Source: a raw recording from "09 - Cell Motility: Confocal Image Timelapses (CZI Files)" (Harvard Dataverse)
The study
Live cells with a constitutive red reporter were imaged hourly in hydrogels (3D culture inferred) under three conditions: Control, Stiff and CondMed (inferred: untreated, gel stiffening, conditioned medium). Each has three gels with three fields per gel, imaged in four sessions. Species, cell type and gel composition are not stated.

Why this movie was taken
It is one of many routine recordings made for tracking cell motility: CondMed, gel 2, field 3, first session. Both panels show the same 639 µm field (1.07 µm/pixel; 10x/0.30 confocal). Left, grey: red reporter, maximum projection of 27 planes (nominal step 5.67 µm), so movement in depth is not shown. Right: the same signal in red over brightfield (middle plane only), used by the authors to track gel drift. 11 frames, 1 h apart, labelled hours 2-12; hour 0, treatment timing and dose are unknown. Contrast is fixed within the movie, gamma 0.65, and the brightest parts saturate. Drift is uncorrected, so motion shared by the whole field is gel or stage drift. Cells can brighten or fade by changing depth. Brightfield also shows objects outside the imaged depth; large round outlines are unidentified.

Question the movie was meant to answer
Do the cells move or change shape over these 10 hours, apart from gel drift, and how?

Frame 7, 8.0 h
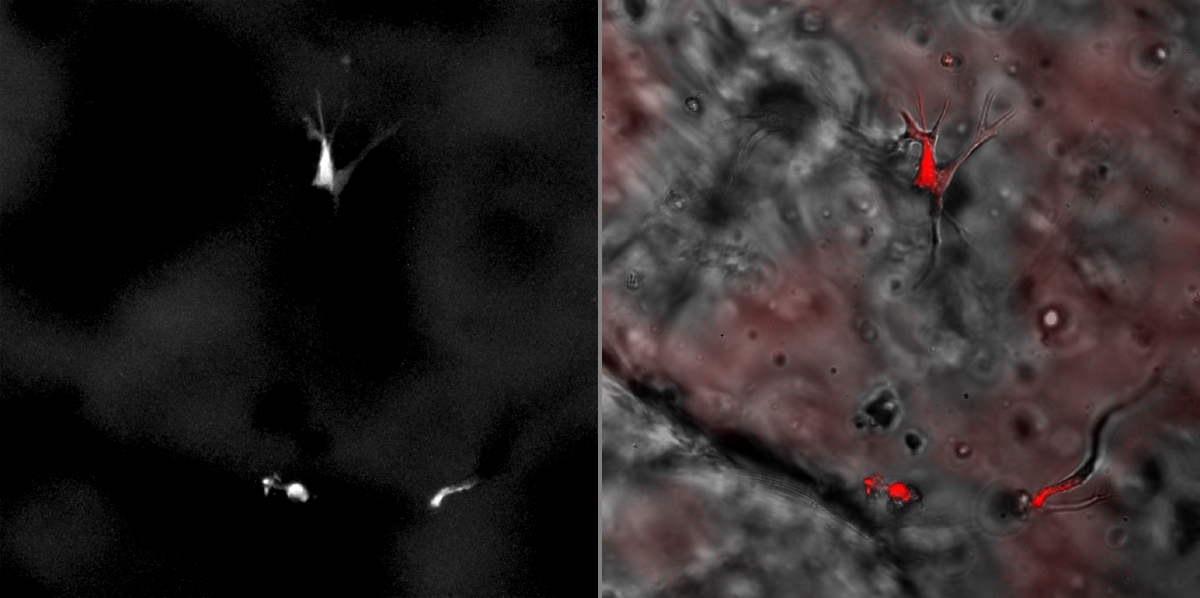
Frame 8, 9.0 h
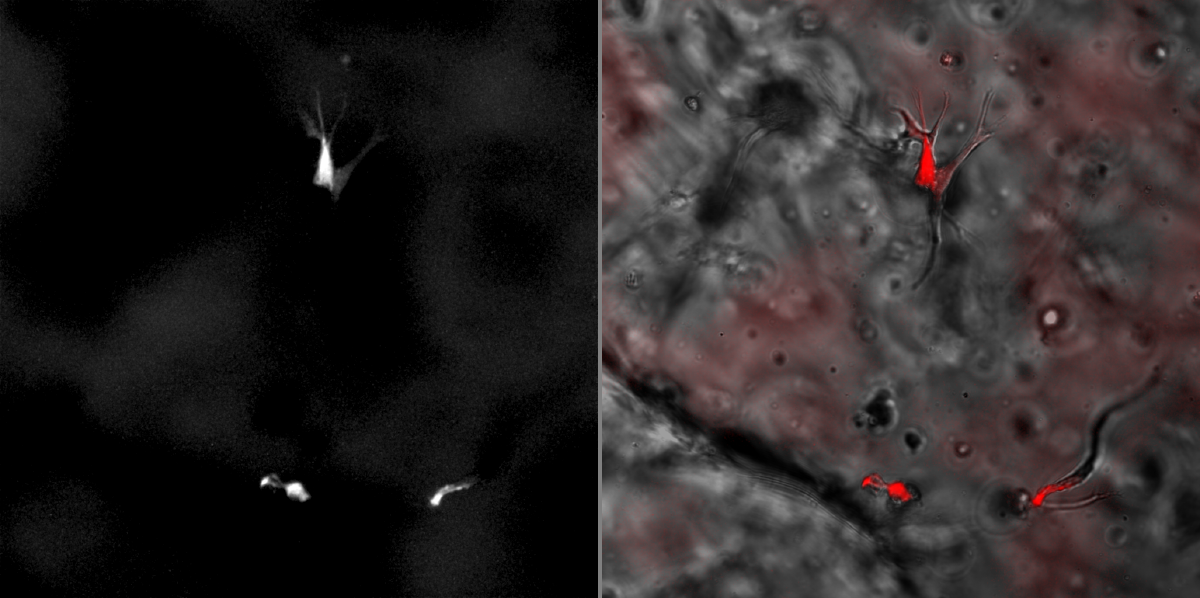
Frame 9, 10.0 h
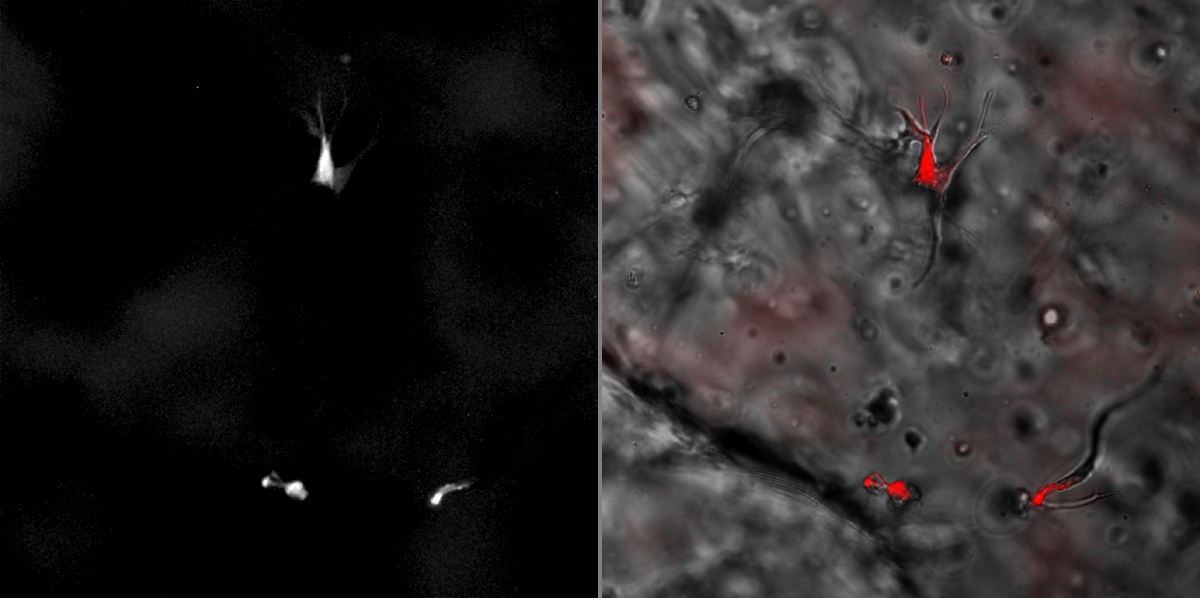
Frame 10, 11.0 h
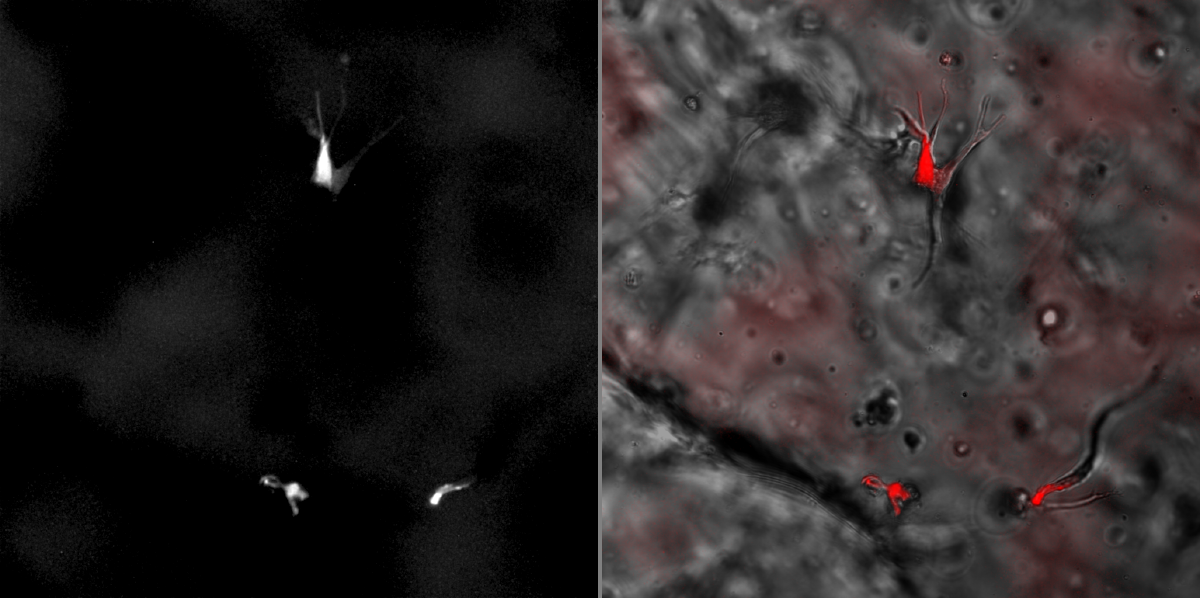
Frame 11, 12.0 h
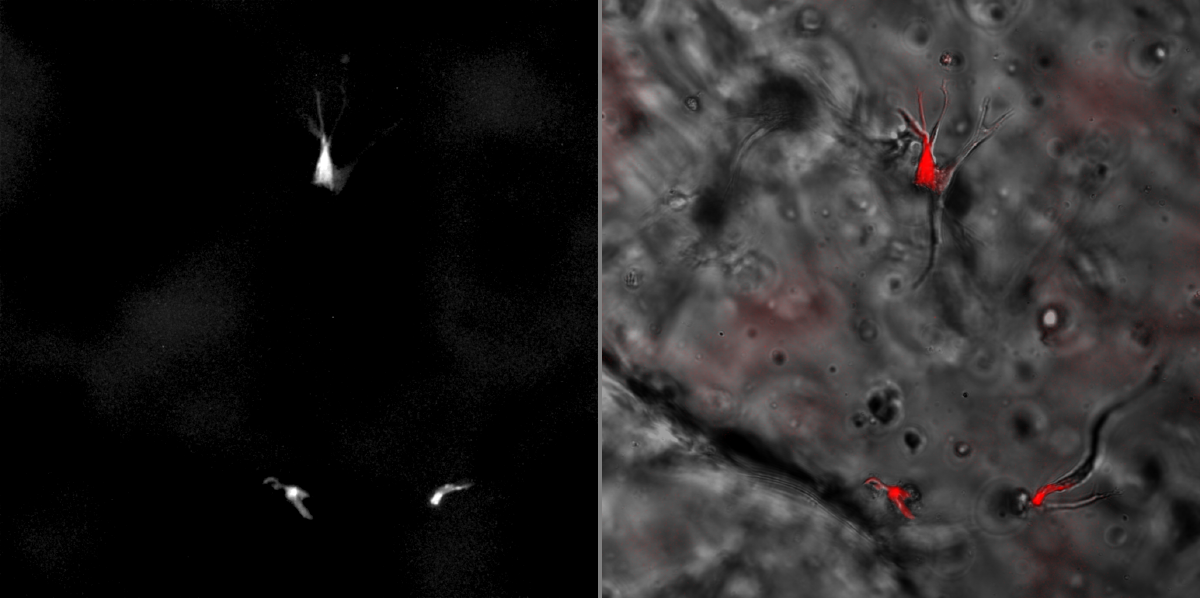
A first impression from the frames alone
A second arm grows as the knob of the first arm empties. Seen: the older arm carries a bright terminal knob through 10 h. At 11 h a new protrusion leaves another side of the body while the knob shrinks. At 12 h the new arm is longer and wider and the old one is a dim hook. For the preceding hours reporter only moved within one arm. Established: protrusions of one cell can compete through shared actin, membrane, tension or Rho-GTPase signalling. Inference: this may be the start of repolarisation, or pressure-driven transfer of cytoplasm. Two consecutive frames favour a real arm, but rotation of the cell remains possible and the movie ends before any body displacement could follow.

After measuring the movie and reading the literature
A cell swaps one arm for another
In the last two hours of the recording, one cell in a gel put out a new arm about 15 micrometres long from the side of its body while the bright swelling at the end of its older arm emptied; whether one caused the other cannot be told.

What cannot be tested comes first. Only maximum projections, hourly frames and a movie that ends at 12 h are available, so neither the volume of each arm nor the order of events can be measured. The case is one cell in two frames, and the only one of 27 red objects scanned in six movies with this exact event.

The compact cell beside the dark boundary keeps the same layout for nine hours: a bright body and one arm to the left ending in a bright knob. The region below the body contains no reporter from 2 to 10 h, then 13.8 units at 11 h and 27.5 at 12 h, with the same pattern at every threshold. Over 10-12 h the old arm falls from 51.4 to 34.4 to 11.6 units, while its tip hardly moves. The first reader's description is right. The new arm also points 32 degrees further to the right at 12 h.

Could the projection have produced it? In part. An arm hidden under the body in depth would look new once it swung out. Arms can also seem to appear: in a control movie a red arm 'grows' at 5 h but is in brightfield from the start. Here brightfield at 10 h shows a round lump but no arm, and texture reaches the new tip only at 12 h. Neighbouring cells do not dim. Rigid rotation about the two fixed ends is rejected for the last hour, since the tip moves 14 um along that axis. A flexible arm swinging out before 11 h is not excluded.

What does it mean? The best reading is ordinary protrusion turnover. That it starts a turn is possible: the body core moves 3-5 um toward the new arm, but at two thresholds it ends only about 1 px beyond its position at 2 h. Competition or flow between the arms is untested, and several results speak against a simple transfer. The body loses signal as well, the total falls 26%, old arm and body change together rather than oppositely, and the old arm dipped at 5 h with no new arm in the box.

None of five other movies repeats it. One has a cell that goes from two-ended to round and out again within two hours. Nothing can be said about treatment.

The record does not mention it and no paper was found. The nearest paper opened shows that an extending pseudopod suppresses a second one, and that stem-cell pseudopods grow for about eight minutes, far below the frame interval. Fibroblasts turn arms over on the spot in collagen and dendritic cells retract losing arms. The finding is real but ordinary.

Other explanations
1. Swing or rotation of an arm already present in depth (about 15%). For: an arm pointing along z under the body would be hidden in a maximum projection, and the arm points 32 degrees differently at 12 h. Against: left tip (488,260 to 489,263) and right prong (502,308 to 502,307) stay put, so a rigid cell could turn only about the line joining them; the new tip would then keep its position along that line, but it moves from 43.4 to 56.5 px (14 um), with the perpendicular part 23.8 to 21.9 px. Rigid rotation is rejected for 11-12 h; swinging of a flexible arm, or any motion at 10-11 h, is not.
2. An arm already present that only became visible in red by depth or focus (about 5%). For: it happens in Control Gel1 Image1 at 5 h, and in this movie the branched cell's side arms are in brightfield before they are red. Against: at 10 h brightfield (one plane only) shows a round lump but no arm; texture at the new tip appears only at 12 h; neighbours do not dim.
3. Old knob leaving the stack (under 5%). Against: its base and the neighbours remain, the projection covers 27 planes, and brightfield at the old arm changes at the same time.
4. Transfer of cytoplasm from old arm to new (about 10% as main cause). For: opposite trends in two intervals. Against: the body falls too, total projected red falls 26% from 10 to 12 h while the right cell is +3%, and hourly changes of old arm and body go together (r = 0.72, 10 intervals; 0.41 up to 10 h), partly because both follow a field-wide brightness trend (r = 0.48 and 0.72 with the right cell).
5. Damage or death (about 5%). Falling total fits weakly; a growing arm and a sharp outline do not.

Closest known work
Nearest opened: PMC7725310 (passages). About 4000 pseudopods in four species including slow mesenchymal stem cells; start of a second pseudopod is strongly inhibited while a first extends; stem-cell tips extend at 0.05 um/s for about 460 s (about 23 um). Same: mostly one arm at a time, similar length. Differs: other cells, sampling in seconds, no emptying knob in an attached arm described in the passages read. What is left as new: only that detail, in one cell.
PMC2764386 (opened, passages): fibroblasts in 3D collagen extend and retract protrusions 'on the spot'; stacks every 10-15 or 15-20 min, measured on maximum projections. Same: turnover with little displacement in a gel. Differs: known cells, collagen, aim was matrix contraction.
PMC7265309 (opened, passages): dendritic cells in pillars and branched channels retract losing protrusions through microtubules, Lfc and RhoA. Same: winning and losing protrusions of one cell. Differs: fast amoeboid cells, mechanism tested.
PMC5893312 (opened, no matching passage): branched protrusions of cancer cells in 3D; not compared further.
PMC3857815 (abstract only): dermal fibroblasts in PEG hydrogels are multipolar; not checked for arm exchange.

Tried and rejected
Transfer budget: does not balance, and cannot be decided with saturation and projection. Old arm against body: they change together, not oppositely, which goes against exchange between those two. Body shift: present from 10 to 12 h at four thresholds but not clear of the 2 h position at two; in my first version I gave it too much weight. Rigid rotation: rejected for 11-12 h only. Field-wide brightness or focus: rejected with two neighbours. Gain/loss scan of 27 objects: flags this event (0.19/0.05, 0.21/0.18) and the void cell, but also the Control Gel1 look-alike, rearranging round cells and objects leaving the imaged depth, so its values are not counts of arm exchange. The a check crop for Control Gel2 and two a check crops cut off the object and were replaced in a check.

